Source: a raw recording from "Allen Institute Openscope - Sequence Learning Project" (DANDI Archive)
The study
Head-fixed mice on a running wheel passively watch three 2 s greyscale natural movie clips (A, B, C) while two-photon microscopy images four visual cortical areas at two depths each. Random-order sessions come before and after training with the fixed sequence A-B-C. The project asks whether cortical neurons come to predict a learned sequence, and whether this is common to several areas.

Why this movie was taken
It is one of many recordings made across training, not chosen for what it shows, and may be uneventful. It covers repeats 24-34 of 500, 2 min into a training session, with 4 earlier training sessions on record. Awake female mouse 703102 (143 days; Cux2-CreERT2;Camk2a-tTA;Ai93) has GCaMP6f in upper-layer excitatory neurons, brighter when a cell fires. Area: posteromedial visual cortex (PM), 267 µm deep. Left: fluorescence; right: same field as dF/F against each pixel's median in this clip, 0% (black) to +39% (white). Flickering speckle is noise. Pixels 1.21 µm; 142 frames, about 0.42 s apart, each averaging 4 raw frames, over 59.32 s; motion-corrected and smoothed. Clips run back to back: A starts at 4.8 s and every 6 s after, B 2 s later, C 4 s later. Recorded running speed is 0 cm/s throughout.

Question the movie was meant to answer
Which cells, if any, change brightness, when, and does this relate to particular clips or their repeats?

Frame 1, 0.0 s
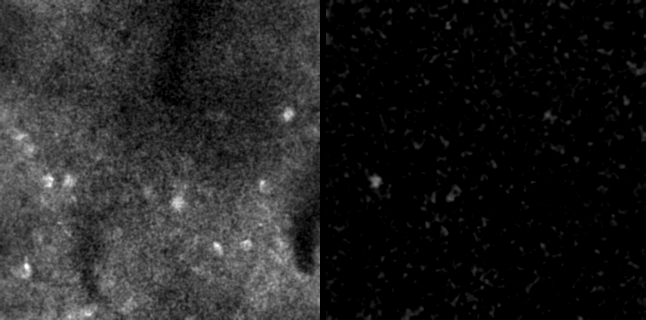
This is a sheet of posteromedial visual cortex, 267 µm down, where Cux2-lineage excitatory neurons carry GCaMP6f. When one fires, calcium enters through voltage-gated channels and the sensor brightens; in other work GCaMP6f rises within tens to hundreds of milliseconds and decays over roughly a second, so brief bursts should span only a few of these frames. PM receives input from primary visual cortex, thalamus and other higher areas, and its cells can be driven by the images as well as by arousal and locomotion. The mouse is not running, so changes in running speed cannot explain what follows. The experiment asks whether cells lock to A, B or C, or come to anticipate the next clip after repeated exposure.

At this moment, about 1.2 s into clip A, the population is mostly quiet. About a dozen somata stand out from dim neuropil, which is crossed by dark gaps that are probably blood vessels. Resting brightness reflects sensor level and baseline calcium as well as firing, so these need not be the active cells. Only one neuron, the left member of a close pair, is clearly above its own median, suggesting recent spiking; two fainter patches are marginal. One frame cannot tie that activity to clip A.

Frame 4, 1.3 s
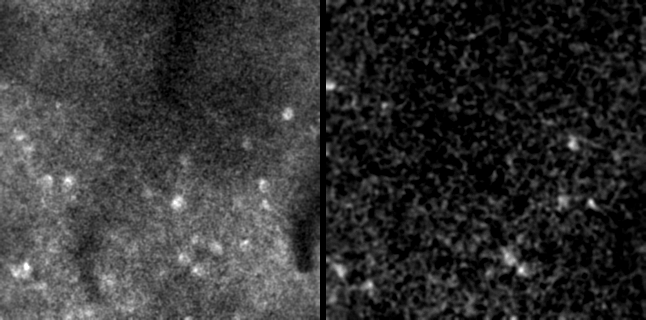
Activity passes between small groups of PM neurons as clip A gives way to B at 0.8 s. By 0.4 s, late in A, the left member of the close pair has brightened further, confirming its earlier signal as a real transient. A neuron above the bright central soma and a soma just below the right-hand vessel also switch on. The upper one shows a ring, as expected for GCaMP6f kept out of the nucleus. The cell below the vessel is quiet again by 0.8 s, exactly as B starts, when a small lower-central soma is briefly active. It and the others fade by 1.3 s. These short transients suggest brief spike bursts.

About 0.5 s into B, a largely different set is up, including two adjacent lower-central neurons, the nearer about 40 µm from that small soma, and several near the right and left sides. The background rises with them, perhaps from shared neuropil input or arousal; resting somata keep their brightness, so brain motion is an unlikely cause. The timing fits a response to B onset, but one transition cannot separate that from spontaneous firing or anticipation.

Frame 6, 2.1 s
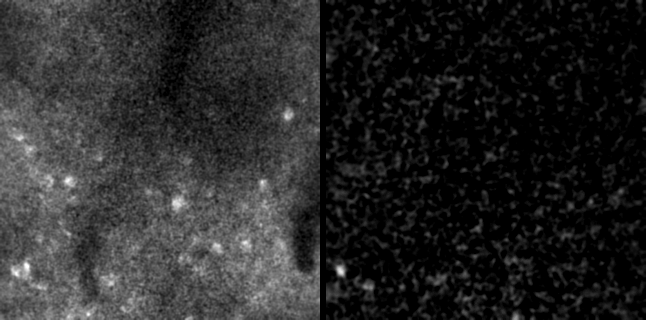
The broad activation early in clip B collapses to a few neurons and then nearly to silence, although B is still playing. At 1.7 s, 0.9 s into B, the upper-left of the two adjacent lower-central cells fires hardest, exceeding the +39% ceiling while its partner fades, so neighbours are not simply driven together. Two cells in the lower-left corner, already faintly up 0.4 s earlier, peak with it. The diffuse background rise is subsiding.

By 2.1 s the lower-central cell is back near baseline. Losing that much signal within one frame suggests a brief burst that has ended, with GCaMP6f releasing calcium quickly. The two lower-left cells decline more slowly, one of them still clearly elevated, so they probably fired longer or slightly later. The left member of the close pair, active late in A, stays quiet through this part of B, so nothing here links it to B. The lower-central cell is a candidate mid-B responder, to be tested on later repeats.

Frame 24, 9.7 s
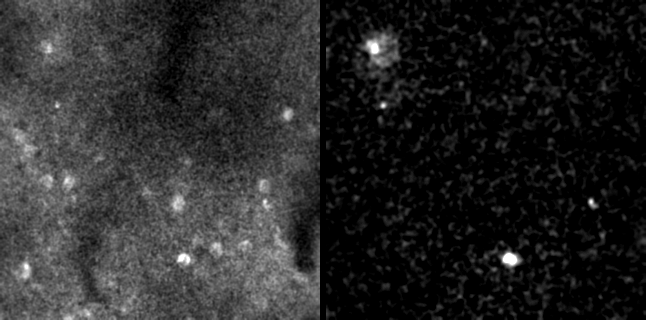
PM stays sparsely active through C, then several cells fire as the next A begins. At 5.0 s, 0.2 s into A, the soma below the right-hand vessel, a neuron above that vessel and two lower-central cells are up together; the neuron above the vessel saturates at 5.5 s and is quiet by 6.7 s. At 6.7 s, 0.1 s before B, the small lower-central soma that lit at the first B onset is up again, a first hint of recurrence at this boundary. The widespread activation seen 0.5 s into the first B does not recur at 7.2 s, which weakens the idea of a reliable population response to B onset.

The candidate mid-B neuron is moderately up from 7.2 s through B, but saturates only at 9.3-9.7 s, 0.5-0.9 s into C. It recurs around B yet extends into C, so it is not locked to mid-B; two cycles cannot establish tuning or anticipation.

At 9.3 s an upper-left neuron also fires, with a halo that is probably active dendrites and neuropil, or out-of-focus light. Two tiny spots lit since 8.4 s brighten together although about 280 µm apart, so they may be axonal or dendritic pieces sharing one source.

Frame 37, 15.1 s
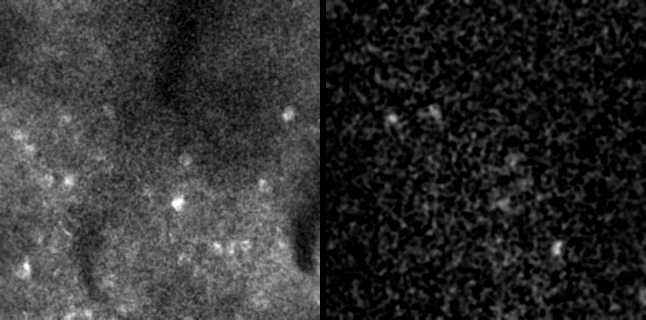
Activity keeps passing between PM neurons, but one small lower-central soma now returns at each A-B boundary. It brightens at 12.6 s, 0.2 s before B, and is fading 0.2 s into B, as it also did around 0.8 and 6.7 s. Three consecutive cycles suggest late-A drive, a response to the change, or anticipation of B.

The candidate's burst in C is nearly over by 10.5 s. The upper-left neuron instead fades gradually through A and is still faint at 13.5 s, longer than GCaMP6f decay after one burst would predict, so it probably kept firing at a falling rate.

A cell left of centre is weakly up as a ring at 11.4 s (0.6 s into A), quiet at 12.6 s, then very bright at 13.5 s (0.7 s into B). Separate bursts in A and B argue against simple clip selectivity.

The candidate mid-B cell is at most faintly up at 13.5 s, so its strong B response is not reliable. By 14.3 s the population is nearly silent late in B. A lower-right neuron switches on at 14.7 s, just before C, and two faint upper-left ones join it 0.3 s into C; the first began too early to be a response to C.

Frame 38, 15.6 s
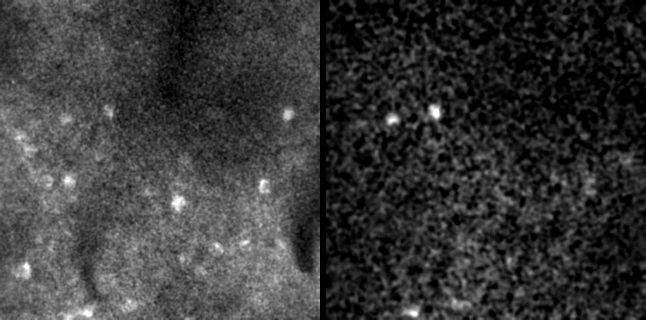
Two upper-left PM neurons that were faint 0.3 s into C are clearly active by 0.8 s. Their strengthening in place makes real calcium transients likely, probably from continued or additional spiking. The lower-right neuron that switched on just before C does the opposite, dropping to near baseline within one frame, which suggests a brief burst spanning the clip boundary. A soma at the lower-left edge switches on, with a weaker neighbour and a marginal rise in a resting soma near the right-hand vessel.

The candidate lower-central neuron, which saturated at nearly this phase of the previous C, shows no comparable burst, so that response does not repeat reliably here. The upper-left pair's rise fits a response to early C, but one repeat cannot separate this from spontaneous firing.

The background now rises further than at any earlier moment, by about 5% across the field and most in the lower half. Resting somata hold their brightness and position, so this is better explained by neuropil activity, axons and dendrites firing together, than by axial motion.

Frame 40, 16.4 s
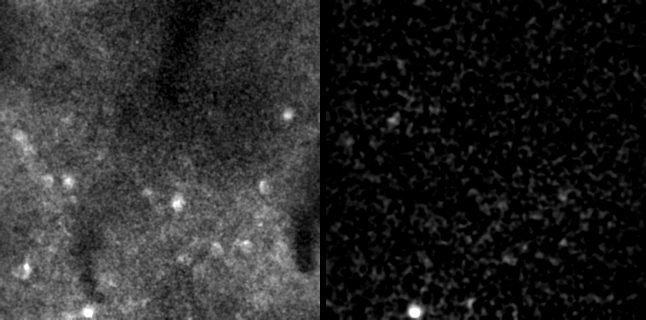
The activity seen early in C breaks up, and by 1.6 s into the clip one PM neuron dominates. The upper-left pair, which peaked together at 0.8 s, decays at different rates: the right cell loses more than half its signal by 1.2 s and is near baseline at 1.6 s, while the left one is still faintly up. They probably stopped firing at different times, although sensor level and calcium handling also vary between cells. Whether they respond to early C needs the next C.

The soma at the lower-left edge dips at 1.2 s, then saturates at 1.6 s. The field shifts by far less than a cell between these frames, so this suggests a second, stronger burst rather than one continuous response. Between these peaks the candidate lower-central neuron and an elongated spot near the lower edge, possibly a dendrite, light up briefly. The candidate's firing 1.2 s into C again shows that it is not confined to B.

The diffuse background rise also subsides, consistent with waning neuropil activity.

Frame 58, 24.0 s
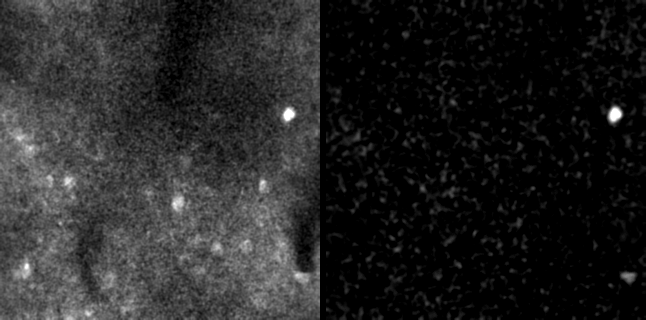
One PM neuron on the right side now dominates, with strong activity spanning clip boundaries. Already bright at rest and briefly active at 18.1 s, it rises again at 20.6 s, 0.2 s before C, and saturates 0.2 s into the clip. It sags by 22.3 s, then surges at 22.7 s as C ends and is still saturated 1.2 s into A. This rebound shows repeated bursts rather than slow decay after one. Thin processes beside the soma light up with each burst, at 21.0 and 22.7 s, consistent with back-propagating spikes in its dendrites. They fade before the soma, perhaps because thin dendrites clear calcium faster. Starting before C, it is not simply a C response.

The soma below the vessel saturates at 18.5 s, late in A, and stays up 0.1 s into B with an elongated process nearby. The small lower-central soma is up with them at 18.5-18.9 s, its fourth consecutive A-B boundary. The vessel-side soma is silent at 20.2 s, fires strongly at 23.6 s in mid-A and is faint by 24.0 s, so it recurs in A.

The upper-left pair is not active 0.7 s into the new C, weakening the early-C interpretation.

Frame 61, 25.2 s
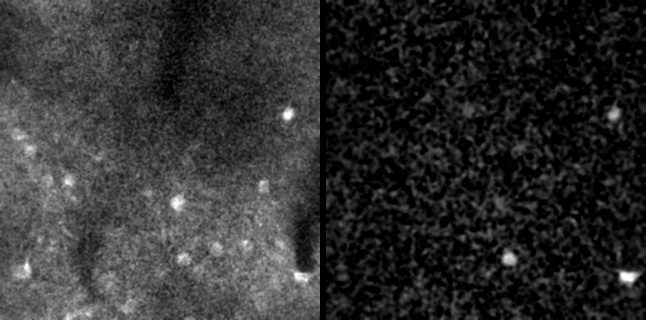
Activity shifts to the lower PM neurons as clip A gives way to B, while the right-hand neuron winds down. That neuron stays bright through late A, then fades by 25.2 s, consistent with its firing tapering off and calcium clearing.

The small lower-central soma is silent at 24.4 s, bright at 24.8 s (B onset), then back near baseline 0.4 s later, when the candidate mid-B neuron, about 40 µm away, is up instead. Their separate timing argues against common motion or shared neuropil. This is the fifth A-B boundary in a row at which the small soma lights, so chance is becoming unlikely; late-A drive, a response to the change and anticipation all remain possible. The candidate again rises about 0.5 s into B, as in the first two cycles, but it was weak or absent in the two after that.

The soma below the vessel stays weakly active through late A, then saturates 0.4 s into B. It has now been active late in A in four of the five cycles, stronger evidence of recurrence than of tuning to B. The background also lifts slightly, probably with neuropil activity.

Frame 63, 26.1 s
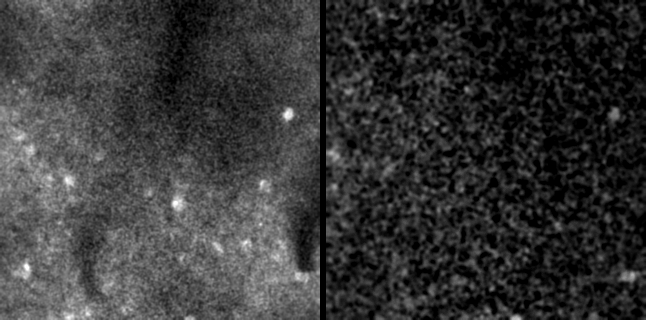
PM's early-B activity winds down, leaving almost no soma strongly active by 1.3 s into the clip. The soma below the vessel falls from saturation to a faint signal over 0.9 s, as expected when firing stops and GCaMP6f releases calcium. The candidate lower-central neuron instead stays up, slightly brighter at 0.9 s into B, then returns to baseline within one frame. It probably fired again or kept firing before stopping. It also peaked 0.9 s into the first B and was up through the second, which makes recurrence in B plausible, although it has also fired in C.

The right-hand neuron keeps fading slowly, with no sign of a new burst.

At 26.1 s the background lifts by about 5%, most on the left side, with patches at the left edge and a clear signal from a cell or process cut by the lower edge, which was also bright in the previous B. The resting somata keep their brightness, so neuropil input is a likelier source than an axial shift. None of it can yet be called anticipation of C, still 0.7 s away.

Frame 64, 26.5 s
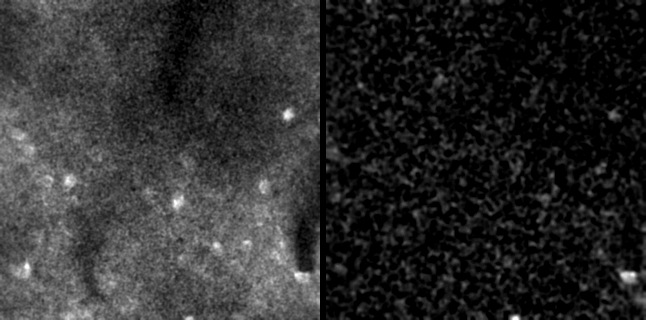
Two PM cells become active late in B while the rest of the population stays quiet. The soma below the vessel, which had decayed to a faint signal, brightens sharply again by 1.7 s into the clip. GCaMP6f cannot rise like this by decay alone, so the cell probably fired a second burst. That makes it less likely that this cell simply marks B onset. The signal at the lower edge strengthens further in place and is probably part of an active soma or dendrite cut by the field edge. It was also bright in the previous B, so it may recur in this clip.

C is still 0.3 s away, so both rises could reflect late-B images, spontaneous firing or anticipation; later repeats must decide.

The left-side background lift subsides within one frame while resting somata keep their brightness, as expected from a brief wave of neuropil activity. The right-hand neuron is now almost at baseline.

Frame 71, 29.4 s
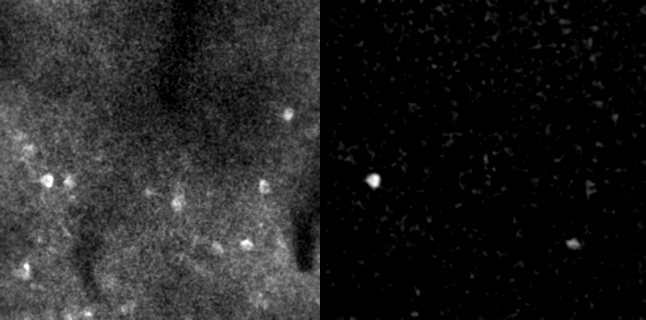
PM's activity through C and into the next A is carried by a few neurons in turn. A lower-right neuron, barely up as C starts, saturates 0.5 s into the clip and stays so at 1.0 s, then is faint at 1.4 s. It is already rising again 1.8 s into C, peaks 0.2 s into A and fades by 0.6 s, so it probably fired at least two bursts, the second starting before the clip boundary, rather than one C-locked response.

A resting-bright neuron near the right-hand vessel is up late in C and early in A, then nearly quiet; having started before A, it could be anticipating A or firing spontaneously. The left member of the close pair then switches on within one frame, 0.6 s into A. It was active in the opening A but not in the same part of the intervening ones, so this is only a hint of recurrence.

The soma below the vessel and the lower-edge signal both fade as C begins, losing half to two thirds of their signal in one frame. GCaMP6f can fall that quickly once a brief burst ends, so their late-B rise still reads as firing.

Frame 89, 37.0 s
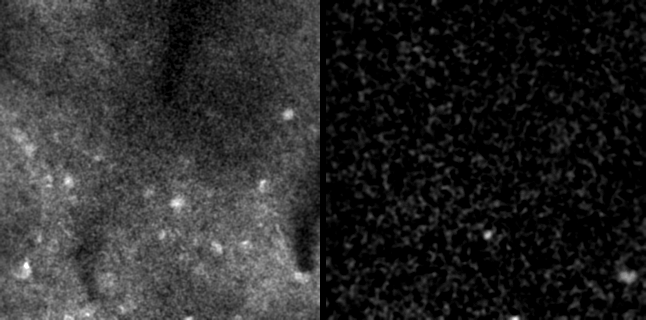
PM again shows isolated bursts, but one cell keeps returning at the A-B transition. The small lower-central soma saturates at 30.7 s, 0.1 s before B, is fading at 31.1 s, stays quiet through the cycle, then is bright at 36.6 s, 0.2 s before B, and fading at 37.0 s. That makes seven consecutive A-B boundaries, so its firing is tied to this point in the sequence. It rises before or just at B onset, favouring late-A images or anticipation over a slow B response. The candidate neighbour, by contrast, is silent through the B at 30.8 s, so its link to B is not reliable.

The soma below the vessel peaks late in A at 30.3 and 36.2 s and decays into B, another recurrence late in A rather than at B onset.

C recruits little at the moments around 0.4 and 1.7 s. The lower-right neuron does not repeat its strong early-C activity, weakening any C-locking. In mid-A (35.8 s) an upper-left neuron saturates, is still up at 36.6 s and gone by 37.0 s, consistent with firing that lasted somewhat longer than one burst.

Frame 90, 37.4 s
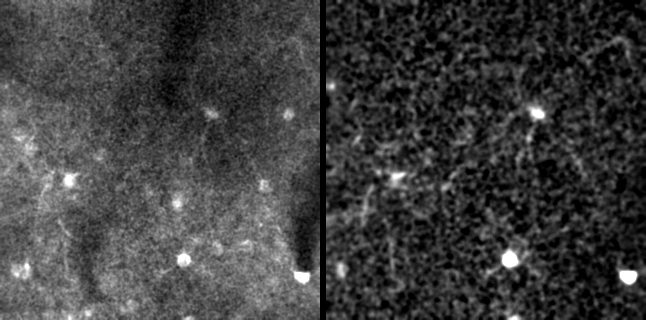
Early B recruits several PM neurons together. By 0.6 s into the clip, the soma below the vessel has climbed back to saturation, and the candidate lower-central neuron saturates just as the small boundary soma beside it goes quiet. Short processes beside the candidate light up too, as expected if spikes invade its dendrites. Another neuron, well above the bright central soma, switches on with a thin process trailing below it, so real firing is likely. The right member of the close pair brightens, mainly along one edge.

The order echoes the cycle at 24.8-25.2 s: small soma at B onset, candidate next. The small soma's timing recurs every cycle; the candidate's does not, but this strengthens its case for an early-B response.

The background rise is the largest so far, and thin processes appear across the field, as expected when many axons and dendrites carry calcium at once. The central soma is slightly dimmer than usual, so a small focus change may add to this. The small soma and the candidate lie about 40 µm apart, however, and fire separately in other cycles, so an axial swap does not explain their order.

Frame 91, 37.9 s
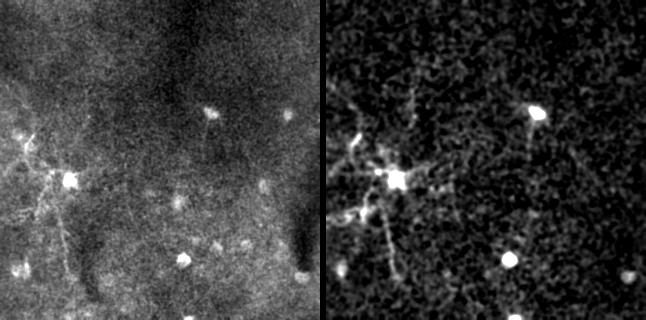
One left-side PM neuron, the right member of the close pair and already bright at rest, now fires strongly 1.1 s into B, apparently filling its dendritic tree with calcium. Its soma, raised mainly along one edge 0.4 s ago, saturates throughout, and processes converging on it brighten with it, including a long one descending from it. This fits a burst whose back-propagating spikes open dendritic calcium channels. The brightest segments may be local calcium entry or simply dendrites lying in the plane, and some could belong to another cell. Several of these processes were already faintly visible at 37.4 s, so this activity had probably begun then.

The upper neuron stays saturated, and the candidate lower-central neuron remains bright as its short processes fade, consistent with faster dendritic clearance. The soma below the vessel loses about half its signal in one frame, as expected once a brief burst ends. The signal at the lower edge is bright again in B, as in several earlier cycles. The left-side burst could reflect mid-B drive or spontaneous firing; one repeat cannot decide.

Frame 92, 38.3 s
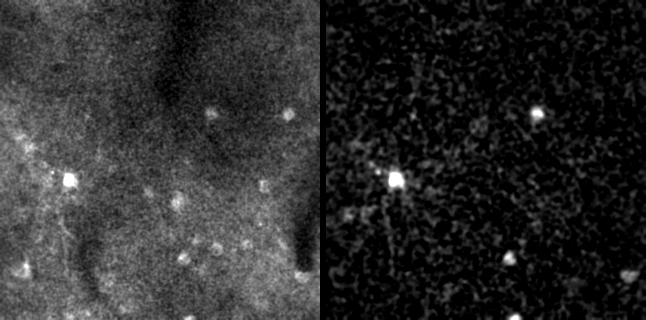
PM's mid-B burst is ending, with the left-side neuron's dendrites losing their calcium signal before its soma does. By 1.5 s into B, the bright segments beside it have nearly vanished and the long descending process is barely traceable, while the soma stays saturated and two tiny spots next to it remain. Thin dendrites have more membrane per volume, so they probably extrude calcium faster. The clipped soma cannot show whether firing has stopped.

The upper neuron and the candidate lower-central neuron also dim together, consistent with spiking that has ended and decaying GCaMP6f signal. The vessel soma stays faintly up, and the lower-edge spot remains bright.

A lower-left soma drops to baseline within one frame. The resting cells are close to their usual appearance, so a change of focus is at most a minor contributor to the dendritic loss. No new neuron switches on 0.5 s before C, so this moment offers no sign of anticipation.

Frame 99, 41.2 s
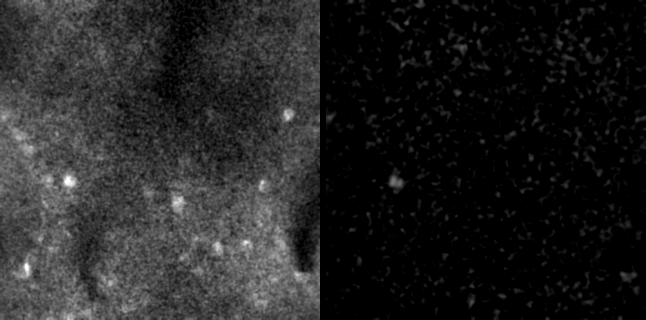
PM's mid-B burst winds down through C, leaving the population almost silent 0.4 s into A. The left-side neuron's signal declines for nearly 3 s across both clip boundaries, with no rebound at either. That outlasts GCaMP6f decay after a brief burst, so it probably kept firing at a falling rate or had a large calcium load to clear.

An upper-left neuron switches on 0.3 s into C and is clear at 0.7 s, a possible early-C response, but it is faintly visible again at A onset. Late in C, a soma near the lower edge and a weak lower-right patch appear briefly.

Just before C (38.7 s), the soma below the vessel saturates for one frame, a fresh burst, while the candidate lower-central neuron falls near baseline and then returns 0.4 s later, 0.3 s into C, so it too probably fired twice. The upper neuron appears to stretch sideways because a second cell about 13 µm beside it, which fired alone in earlier cycles, takes over as the first fades. Separate timing in neighbours suggests local sequences of firing rather than common drive. None of this is convincing anticipation of C or A.

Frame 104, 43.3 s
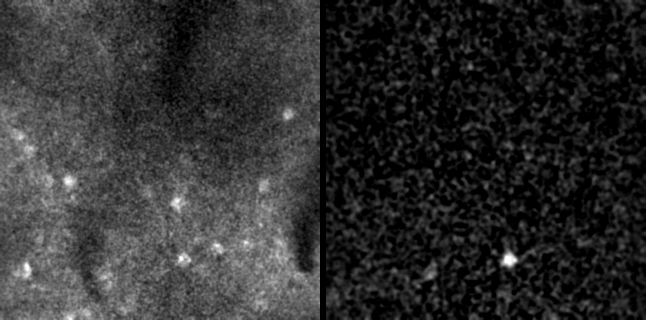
Two lower-central PM neurons about 40 µm apart again fire in turn as A gives way to B. The small boundary soma is quiet late in A, weakly up 0.1 s into B, then gone 0.4 s later, when the candidate mid-B neuron saturates and a thin process running from it, probably a dendrite, faintly lights up. This is the small soma's eighth consecutive A-B boundary, so its tie to this transition is clear even though its strength varies. The same handover appeared at 24.8-25.2 s and 37.0-37.4 s. Resting somata are steady, so firing explains it. The candidate fits an early-B response that appears in some cycles and not others. The small soma's firing is early enough to be late-A drive, a fast response to the change or anticipation, which a fixed sequence cannot separate.

The soma below the vessel is faint through A, peaks 0.3 s before B, fades as B starts and is silent 0.5 s into B. That extends its recurrence late in A. The left-side neuron finally returns to baseline mid-A.

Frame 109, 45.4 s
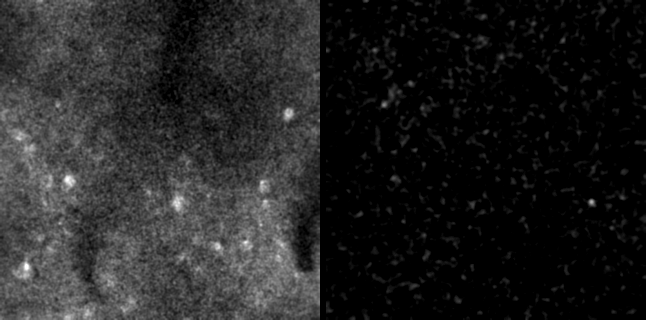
PM's mid-B activity peaks and then decays as C begins, with two cells repeating their timing from the previous cycle. The candidate lower-central neuron climbs further, saturating 1.0 s into B, then fades stepwise to a trace 0.2 s into C. That pace fits spiking that ends mid-B and GCaMP6f calcium then clearing. It has now been clearly up in B in five of eight cycles, usually strongest 0.5-1 s into the clip, but it has also fired in C and has skipped B altogether, so the link is real only in part.

The left-side neuron also brightens 1.0 s into B, close to its 1.1 s phase last time, but more weakly and without its dendritic tree, probably reflecting fewer spikes. A soma beside the lower-left vessel peaks with them and is gone 0.8 s later.

By 0.6 s into C, somata are nearly silent. The tiny right-hand spot and a tiny upper-left one are faintly lit together, the same two distant spots that brightened together at 8.4-10.5 s, so they probably share a source. The background also dims, as expected if neuropil activity falls. Nothing here clearly responds to C.

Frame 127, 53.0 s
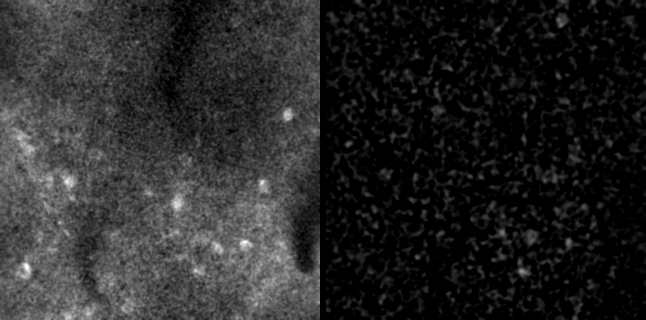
PM stays active in single brief bursts, and the small boundary soma again fires exactly as A gives way to B. It is silent at 48.4 s, bright at 48.8 s and back near baseline 0.4 s later, its ninth consecutive A-B boundary. The candidate neighbour stays silent through this B, so the small soma does not need it.

Beside the right-hand vessel a thin process is strongly lit at 47.5 s in mid-A, dims, then lights again at 48.8-49.2 s, up to 0.4 s into B, and is back near baseline by 50.5 s. It had also lit at 18.9 and 21.0 s, so it is not tuned to one clip. A soft glow at its lower end rises with it each time, probably an out-of-focus soma, which favours spikes invading a dendrite.

A lower-central soma, lower-right of the candidate, saturates 0.3 s into A at 47.1 s and is faintly up 0.2 s into the next A, a hint of recurrence early in A. Late in C (45.9 s) an upper-left neuron brightens with the two tiny distant spots. A soma near the lower edge fires in mid-B and another upper-left cell late in C (52.2 s), while the left-side neuron does not fire in B.

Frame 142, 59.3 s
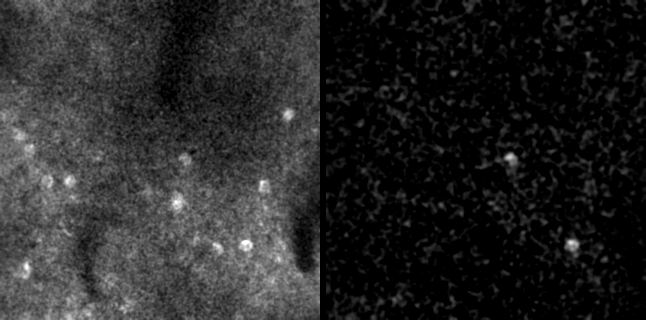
PM stays sparse, and the small boundary soma lights once more at the change from A to B. It is up at 54.7 s, 0.1 s before B, and quiet 0.3 s into the clip. It has now fired at all ten A-B transitions and at no other point, so its activity is locked to this moment of the sequence. Late-A images, the change itself and learned anticipation remain open, because B always follows A here.

A neuron near the right side brightens 1.1 s into A and fades as A ends. The left member of the close pair rises at 54.3 s, saturates just before B and is fading 0.3 s into it, together with a small cell below the pair and then a faint trail, probably a dendrite. Its earlier bursts also fell in A, but in only a few cycles, which leaves a loose link to A. The candidate shows no burst in this B.

In C, a lower-edge signal and then a weaker cell beside the right-hand vessel appear one at a time. At 0.5 s into A, the soma above the bright central cell and a lower-right soma are both clearly active, so real bursts are likely, but neither response is established as recurring at this phase.

